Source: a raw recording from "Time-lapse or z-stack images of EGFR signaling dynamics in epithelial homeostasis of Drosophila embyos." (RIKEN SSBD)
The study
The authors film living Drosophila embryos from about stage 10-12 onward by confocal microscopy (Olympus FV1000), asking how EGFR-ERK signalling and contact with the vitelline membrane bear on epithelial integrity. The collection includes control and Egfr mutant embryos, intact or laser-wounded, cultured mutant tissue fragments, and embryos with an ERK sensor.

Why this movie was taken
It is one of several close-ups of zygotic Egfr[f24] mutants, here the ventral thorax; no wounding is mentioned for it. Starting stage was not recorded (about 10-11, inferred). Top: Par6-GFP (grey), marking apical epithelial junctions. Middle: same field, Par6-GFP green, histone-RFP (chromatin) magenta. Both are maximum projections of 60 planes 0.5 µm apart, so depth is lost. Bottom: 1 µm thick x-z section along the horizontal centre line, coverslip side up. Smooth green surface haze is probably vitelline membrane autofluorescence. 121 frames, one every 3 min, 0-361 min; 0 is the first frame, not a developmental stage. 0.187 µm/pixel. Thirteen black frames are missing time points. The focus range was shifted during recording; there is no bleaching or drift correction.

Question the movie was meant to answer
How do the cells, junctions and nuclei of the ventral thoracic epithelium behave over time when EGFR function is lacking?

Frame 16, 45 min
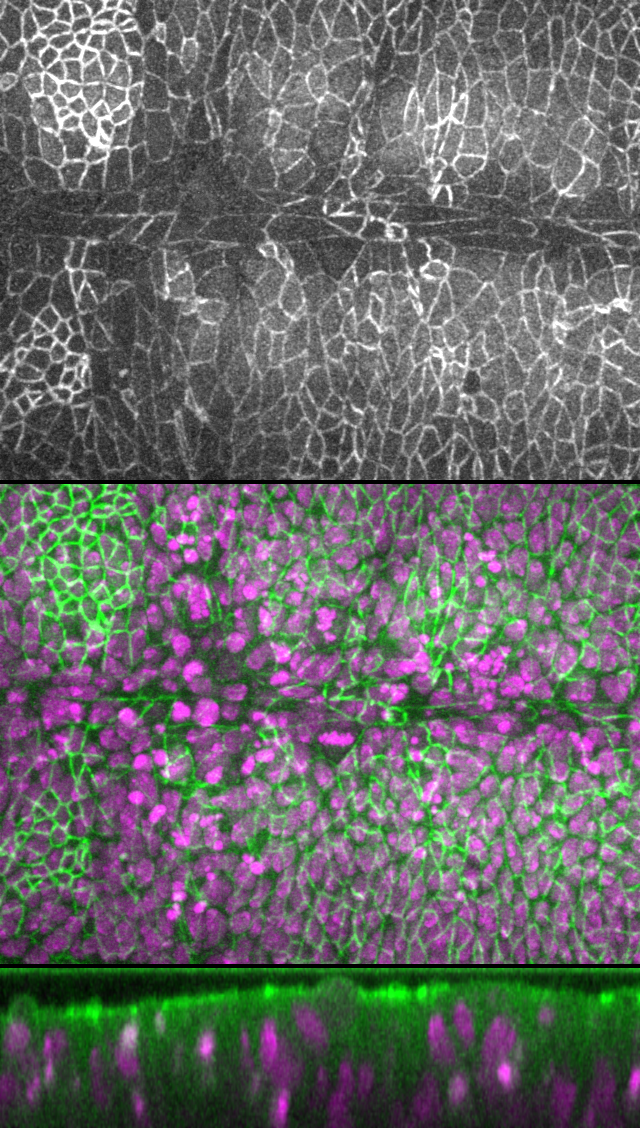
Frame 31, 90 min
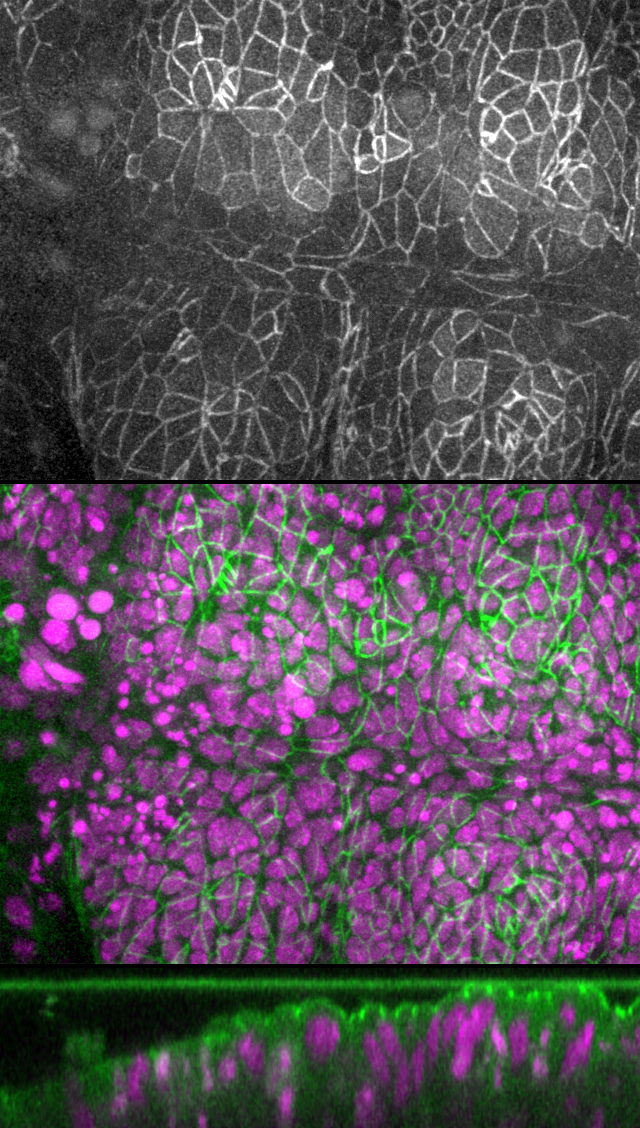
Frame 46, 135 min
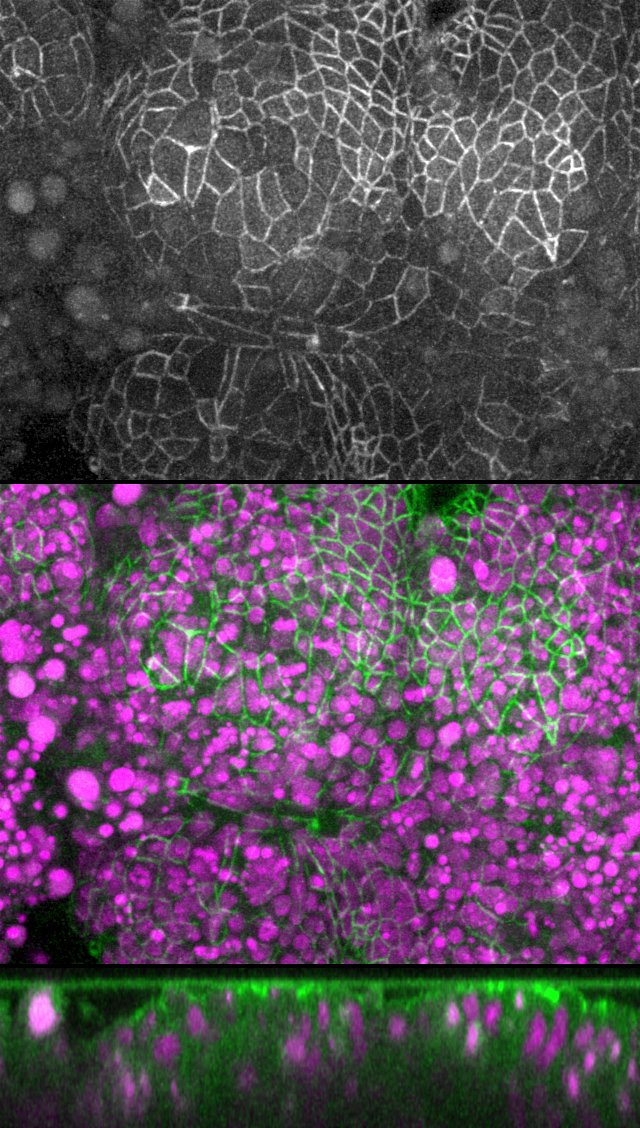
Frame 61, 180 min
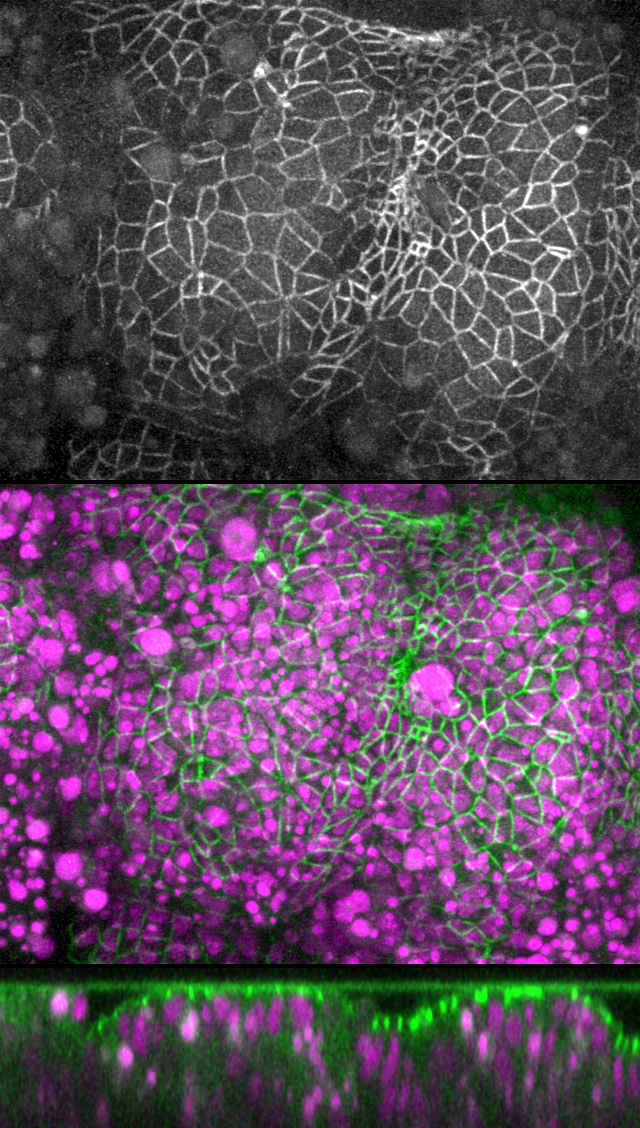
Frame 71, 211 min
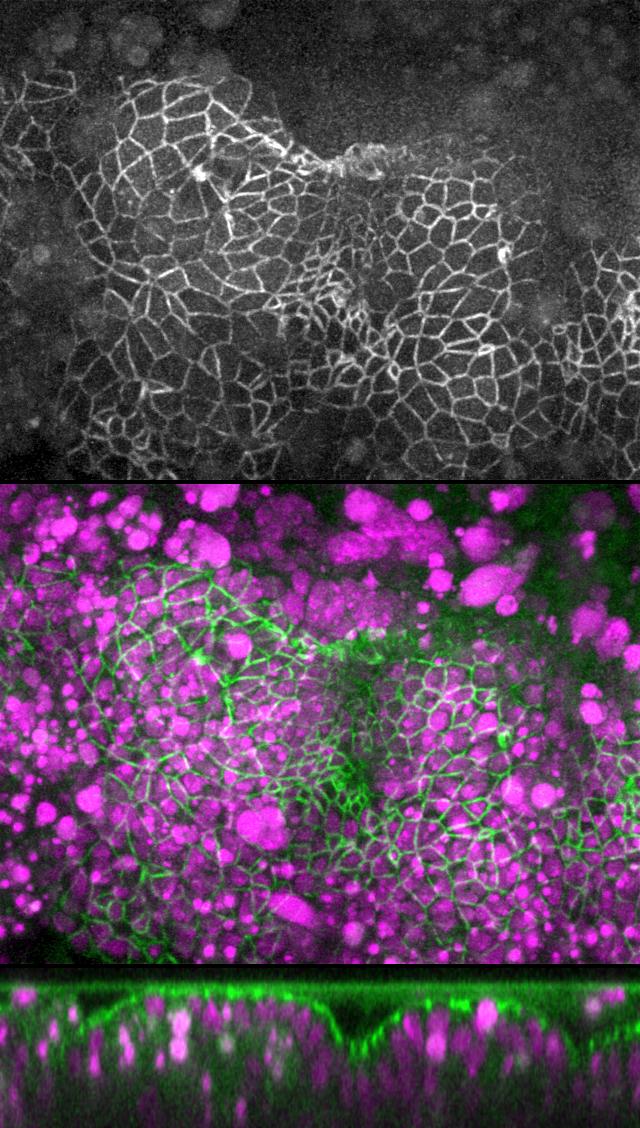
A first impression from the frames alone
Patches that lose contact with the vitelline membrane seem to be the ones that die or lose junctions. Seen: sections show a gap over the anterior and midline ectoderm by about 18-45 min, and compact chromatin first accumulates in this general region. From 111 to 184 min the two segmental bulges stay flattened against the membrane and keep a closed mesh. The anterior bulge then sinks away at about 280 min, and its dorsal rim loses outlines by 280-286 min. Inference: apposition may support or shelter the mutant epithelium, or dying patches may simply shrink away from the membrane. The order of events in each patch would decide. The study itself asks about membrane contact, but the notes never tested this link patch by patch. Caution: Par6 also dims with depth, so chromatin fragmentation is the safer readout.

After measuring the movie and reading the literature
Detachment from the eggshell membrane precedes tissue collapse
In three fly embryos lacking the growth-factor receptor EGFR, one stretch of skin tissue in each was seen to separate from the inner eggshell membrane before it fell apart, as the source paper already reports, but the movies cannot show that separation was the cause, and separated tissue could stay intact for about 50 minutes or more.

What could not be tested comes first. These movies include no control, no manipulation of the membrane and only one x-z section each, so they cannot show that detachment causes death. The test of order patch by patch also came out against the first reader: after removing position and time, compact chromatin does not follow the gap, although the same test recovered a strong synthetic 18-minute lead in 171 of 200 runs. Weaker or slower effects remain possible.

What is seen is narrower. In 3 of 3 collapse events examined, one in each of three Egfr-mutant embryos, a gap to the vitelline membrane was visible first. In the head it was 2-4 um at 15-21 min, with the first extruded cell at 24 min. In the ventral head it was present from 0 min and reached 5-8 um by 60-75 min, with collapse by 93 min. In the present movie the anterior bulge moved from contact (0.9 um until 216 min) to 2.5-3.9 um at 246-270 min, and apical Par6 contrast fell from 151 at 273 min to 54 at 285 min. These events were chosen because they collapsed, and in the last the embryo rolled about 18 um meanwhile, so the same cells are not shown.

Compact bodies were denser in detached than in apposed columns in 6 of 8 time windows, clearly so in 3, which favours the first reader. The same bodies recur between frames, some windows hold only 3-5, and the anterior and midline tissue is both lower and known to die early.

Other measurements limit a simple rule. The posterior bulge kept a strong mesh while 2.9-5.2 um away from 210 to 264 min, when the section stayed within about 10 um of the same place; this is one patch. The anterior bulge held few compact bodies before its mesh vanished, and pale nuclei remained, so junction loss need not follow chromatin condensation; this is one bulge.

The projection could contribute. Par6 dims with depth, sometimes to 31-49 at 7-10 um, and debris with a green layer covers the bulge. Yet contrast was 104-121 at 8.2-8.8 um in the neighbouring bulge just before, so depth alone is unlikely to explain the loss.

The best account, at about 0.6, is that membrane contact supports the mutant sheet but its loss is not sufficient. This rests mainly on the source paper, PMC10108703, which includes this movie as Fig. 4G, calls detachment a key trigger and shows collapse of mutant fragments without the membrane. The idea is therefore published; only the tolerance of detachment for tens of minutes is added, on thin evidence.

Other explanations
1. Position and time confound: head and midline sink by normal morphogenesis and also die first. Probability 0.5 that it explains most of the within-movie association. For: gap exists at 0 min before bodies accumulate; no gap lead after removing position and time. Against: explants in the paper. No control movie to test it.

2. Dying tissue shrinks away, so detachment follows. Probability 0.15 as main cause. For: residual correlation leans to bodies leading by 36 min. Against: Fig3G order, 1 event.

3. Rolling, depth or burial imitates the anterior-bulge mesh loss. Probability 0.2 as the whole of that event, 0.5 as a contributor. For: 18 um of roll between 264 and 285 min; a green layer and debris overlie it; Par6 contrast is as low as 31-49 in some early tissue at 7-10 um. Against: contrast stays 104-121 at 8.2-8.8 um in the posterior bulge at 270-273 min; pale nuclei without mesh remain.

4. Spread from a collapsed edge regardless of contact. Probability 0.4 for the anterior-bulge event. For: mesh lost from the rim beside debris, few compact bodies inside. No speed could be measured; not separable from detachment.

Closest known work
PMC10108703 (opened) is the nearest: same movie, same claim, with devitellinisation and wounding. What is left as new is only a qualification: one patch in this movie remained closed while 2.9-5.2 um from the membrane for 54 min, and no strong local lead of gap over compact bodies was found.
PMC6231689 (not opened, abstract): EGFR ligands and survival in embryonic epidermis; no membrane contact in the part shown.
PMC3226689 (not opened): EGFR/ERK in epithelial repair.
PMC11472926 (not opened): EGFR reduction and clustered apoptosis in pupal larval cells.
Munster et al. 2019 (not opened, cited): attachment of blastoderm to the vitelline envelope.

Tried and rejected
Threshold gap detector returned zero over real gaps; discarded. Loose blob detector marked about 120 ordinary or mitotic nuclei in frame 1; its densities, which showed no consistent excess in detached tissue, were not relied on. The stricter one misses large bodies and can count debris below the epithelium. The apical trace fails where extruded cells touch the membrane. Registration across 276 min is too weak for a retreat speed. Fixed-column persistence '3-9 um for an hour' was replaced by the drift-following value. Not possible: control movies, raw stacks, 3D tracking.

